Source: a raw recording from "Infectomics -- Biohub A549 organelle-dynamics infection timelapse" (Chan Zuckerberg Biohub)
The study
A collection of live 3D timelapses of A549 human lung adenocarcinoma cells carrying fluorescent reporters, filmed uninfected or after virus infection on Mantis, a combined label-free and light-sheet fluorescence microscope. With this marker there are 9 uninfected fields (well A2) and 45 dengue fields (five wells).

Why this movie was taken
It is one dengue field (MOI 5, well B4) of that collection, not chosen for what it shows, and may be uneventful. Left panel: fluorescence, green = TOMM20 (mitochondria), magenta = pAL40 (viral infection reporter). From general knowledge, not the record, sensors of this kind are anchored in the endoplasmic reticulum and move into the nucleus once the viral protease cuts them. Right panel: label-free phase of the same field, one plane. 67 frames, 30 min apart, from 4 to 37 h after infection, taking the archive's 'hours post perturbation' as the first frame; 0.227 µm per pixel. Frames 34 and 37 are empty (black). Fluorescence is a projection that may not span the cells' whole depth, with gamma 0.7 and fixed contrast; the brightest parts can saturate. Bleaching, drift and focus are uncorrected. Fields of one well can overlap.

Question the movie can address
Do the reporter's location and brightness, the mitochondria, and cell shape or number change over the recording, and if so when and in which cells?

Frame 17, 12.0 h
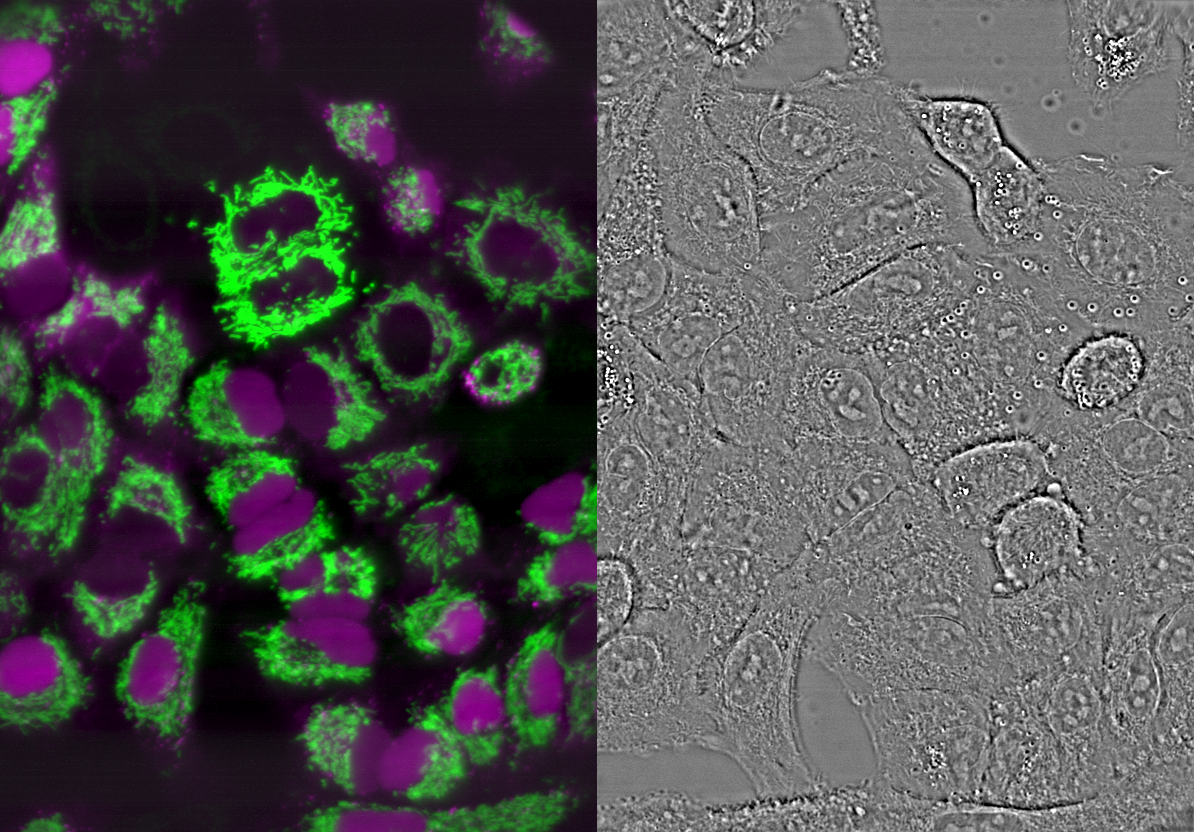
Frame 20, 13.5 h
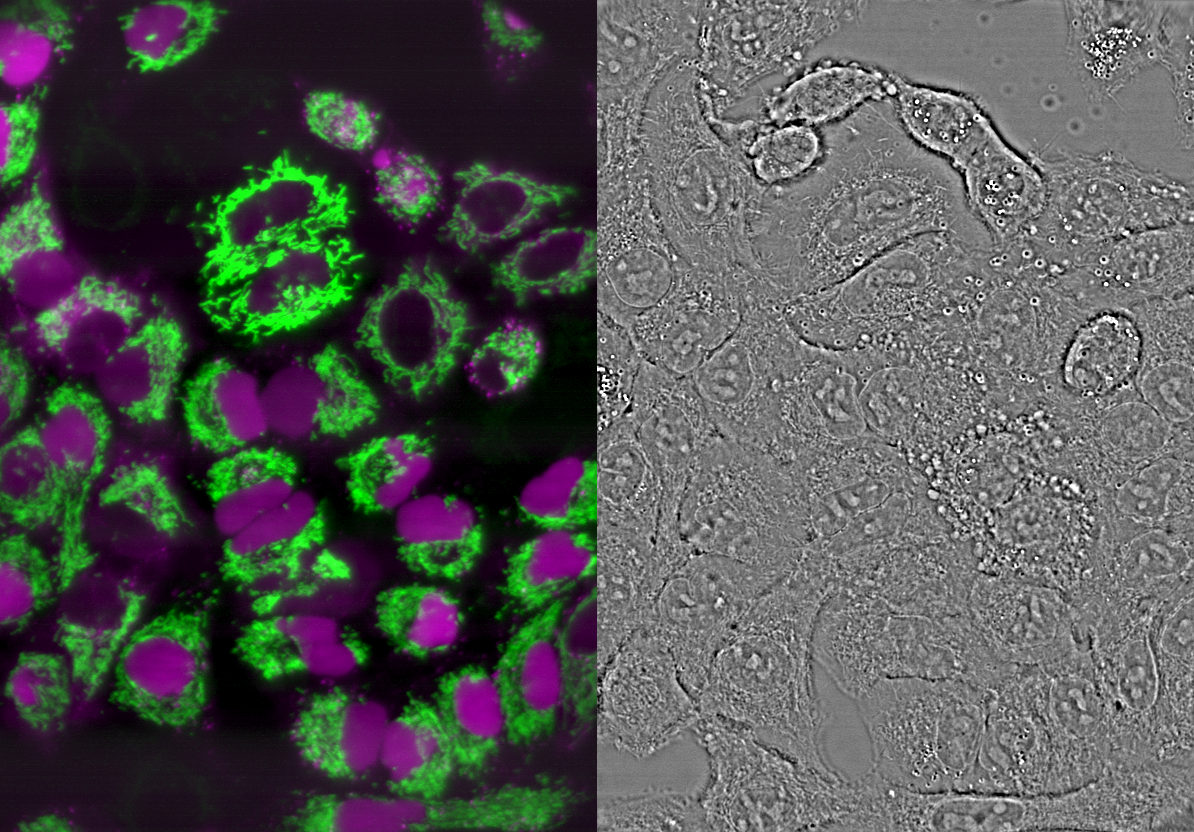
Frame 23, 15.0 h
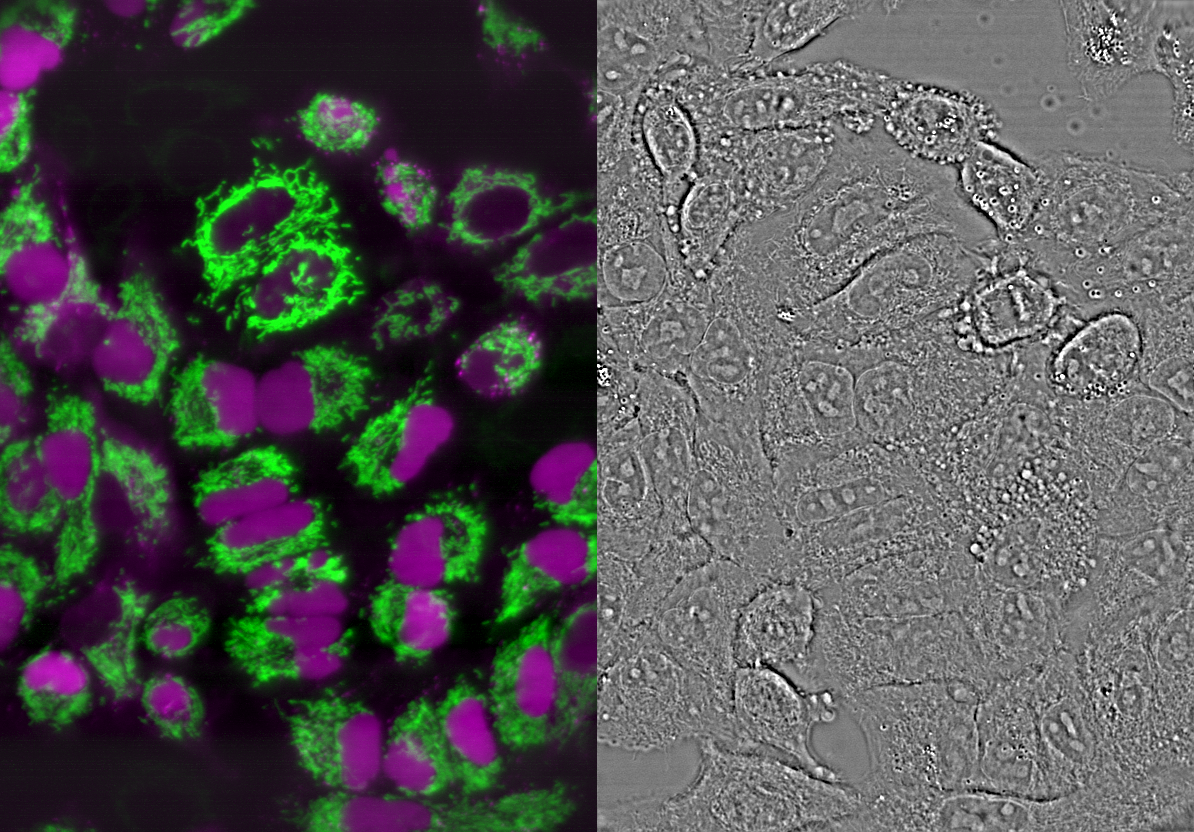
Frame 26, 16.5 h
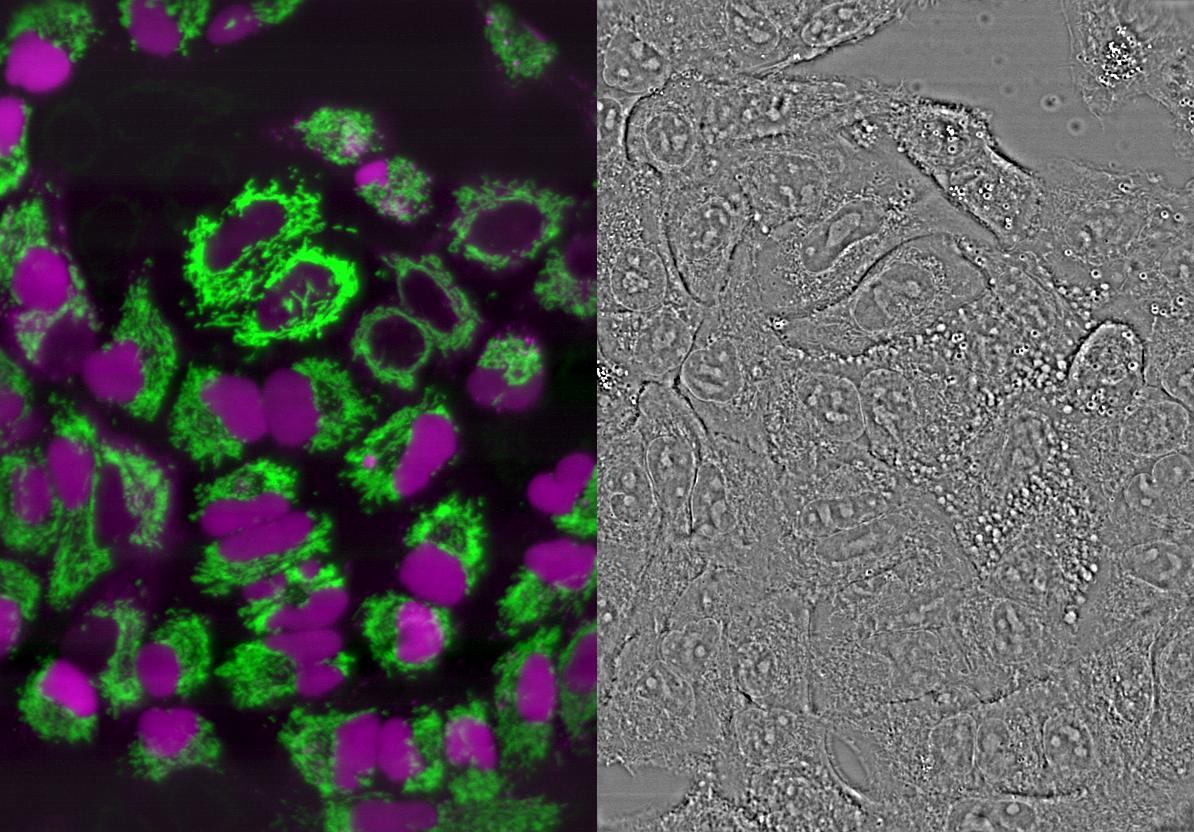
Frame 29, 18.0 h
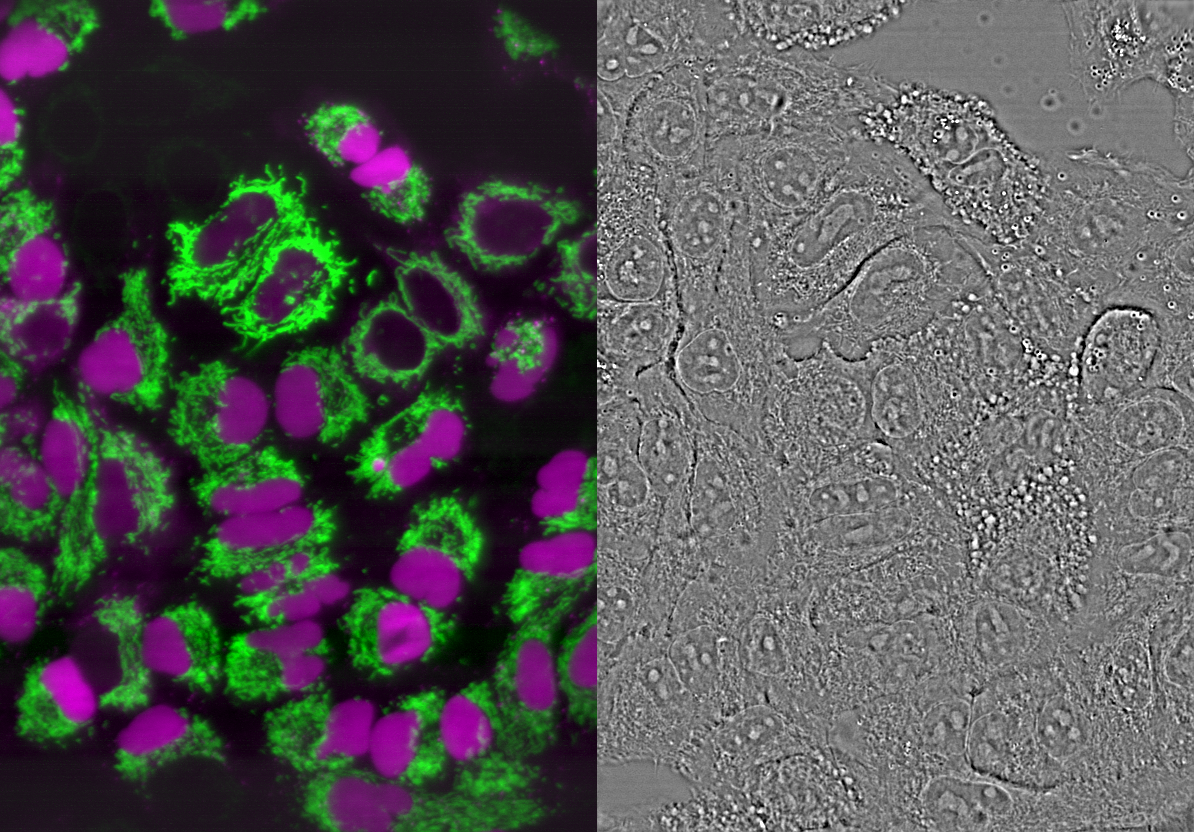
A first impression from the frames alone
One interphase nucleus empties and refills with reporter twice. Seen: nuclear reporter falls at 13.5 h while haze fills the surroundings, and is back at 14.0 h. The notes record a second loss at 17.5 h with recovery by 18 h. The cell never rounds and its mitochondria stay networked. Inference: repeated nuclear-envelope rupture and resealing in a nucleus left misshapen by its last mitosis. The cell survives to the end and its nucleus becomes increasingly fragmented-looking. A link to dengue is untested.

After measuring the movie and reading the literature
A misshapen nucleus leaks and refills three times
In one dengue-infected lung cancer cell, the lobed nucleus left by the last cell division spilled its fluorescent reporter into the rest of the cell and had it back half an hour later, three times in seven hours, and the cell was still there at the end of the film.

One cell of this field leaked its nuclear reporter three times. What cannot be tested comes first: there is no z-stack and no envelope or repair marker, so the opening itself is inferred, and uninfected cells keep this reporter outside the nucleus, so any link to dengue is untested.

The cell's mother divides at 8.5-9 h after infection. By 10 h the upper daughter's nucleus has three lobes. At 10.5 h (missed by the first reader), 13.5 h and 17.5 h the reporter leaves the nucleus and fills the cell; each time the nucleus is full again in the next frame. At 13.5 h the main lobe goes 234, 127, 285 and the cytoplasm 23, 92, 35, while the sister nucleus stays at 331, 322, 370. Of the reporter in the cell outline, 80-83% remains. The missing 17-20% speaks against perfect conservation. The movie is a projection of unknown type, which can distort such sums, but a nucleus leaving the projected depth would not fill its own cytoplasm while its neighbours stay constant. In the first event one fixed cytoplasmic point did not rise (98, 70, 88; moving lobes nearby), so that event rests on the image and the outline's darkest pixels. At 13.5 and 17.5 h the cell does not round and mitochondria stay networked.

The best explanation is transient rupture and resealing of the nuclear envelope in interphase. Whether the lobed shape caused it is open: lobes came first here, but the lobed sister did not leak in the frames viewed, and a nearly convex nucleus in well A3 did leak, once and partially (mean 560, 362, 582; surroundings 36, 73, 36). That makes four events in 2 nuclei, among about 142 reporter-positive objects in five dengue movies at frame 40 (touching nuclei are merged). No clear case was found in A4, B2 or B3, with about 60 weak candidates not viewed and 30-min sampling that would miss most short ruptures.

The record has no paper. The nearest work opened, PMC13761373, shows blebs forming within 12 h of mitosis and about two ruptures per bleb in uninfected fibroblasts. PMC5527285 shows the same escape and return, lasting about 15 min, after myosin-phosphatase depletion in HeLa cells. Dengue protease is reported to alter nucleoporins (PMC7354628); my searches returned no live study of repeated rupture in dengue infection. Only the setting is new. The practical gain is that this reporter also shows nuclear leaks, so the archive could be screened, given a constitutive nuclear marker for the uninfected arm.

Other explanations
1. Nucleus left the projected depth or lost focus: predicts no cytoplasmic gain. Haze appears in 3 of 3 events and the sister is stable. The 17-20% fall in total leaves room for some axial loss but not for the haze. About 2%.
2. Mitosis or abortive mitotic entry: predicts rounding and dispersed mitochondria, as in the real divisions the detector caught. Not seen. About 3%.
3. Spliced or mis-scaled frame: neighbours in the same frames are normal. Below 1%.
4. Brief failure of the pore barrier or of import without a membrane hole, for example from nucleoporin loss reported in dengue (PMC7354628): predicts sustained change in many cells; here three isolated episodes in one cell. Not formally excluded. About 4%.
5. Loss and resynthesis of reporter: does not explain the haze. Below 1%.
6. Dengue contributing to fragility (a cause, not a rival to rupture): untested, about 12%.

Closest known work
Nearest: PMC13761373 (opened, passages). NLS-GFP time-lapse of mouse fibroblasts, with HT1080 also followed; blebs typically form within 12 h of mitosis, mostly before rupture, 2.2 +/- 0.3 ruptures per bleb in wild type. Same: post-mitotic deformation, then repeated ruptures of one nucleus. Differs: no infection; blebs rather than a multilobed nucleus.
PMC5527285 (opened, passages): in HeLa depleted of PPP1R12A, mCherry-NLS escapes and returns (56 events in 292 cells over 4 h, average 15 min), none in 83 control cells; depletion of PPP1R12A or PPP1CB also led to nuclear rupture in A549. Same readout. Differs: provoked, no virus.
PMC7354628 (opened, passages): dengue and Zika NS2B3 alters nucleoporins in Huh-7 (fixed cells, blots); no live rupture events in the passages read.
PMC8657813 and PMC9640912: abstract openings only (ESCRT repair of transient interphase ruptures; live dengue protease reporter of the ER).
Left as new: only the setting, one dengue-infected A549 cell read out by a protease-activated reporter.

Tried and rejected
A loss-only detector gave many motion hits. A haze-gated version recovered all three main events. A stricter one missed these known events, so its negative is discarded. A rebuilt one ranked the three events and the A3 event in its top five of 107 candidates. About 40 further candidates were viewed: divisions, moving nuclei, dying cells or ER-signal changes, no further clear rupture; about 60 lower-ranked ones were not viewed. It only catches single-frame events between valid neighbours (52 triplets in B3, 59 in this movie), so counts are lower bounds. The uninfected comparison was dropped: the reporter does not fill nuclei there. A shape-predicts-rupture count across lobed and smooth nuclei was not done. Total reporter in the A3 cell was not measured.

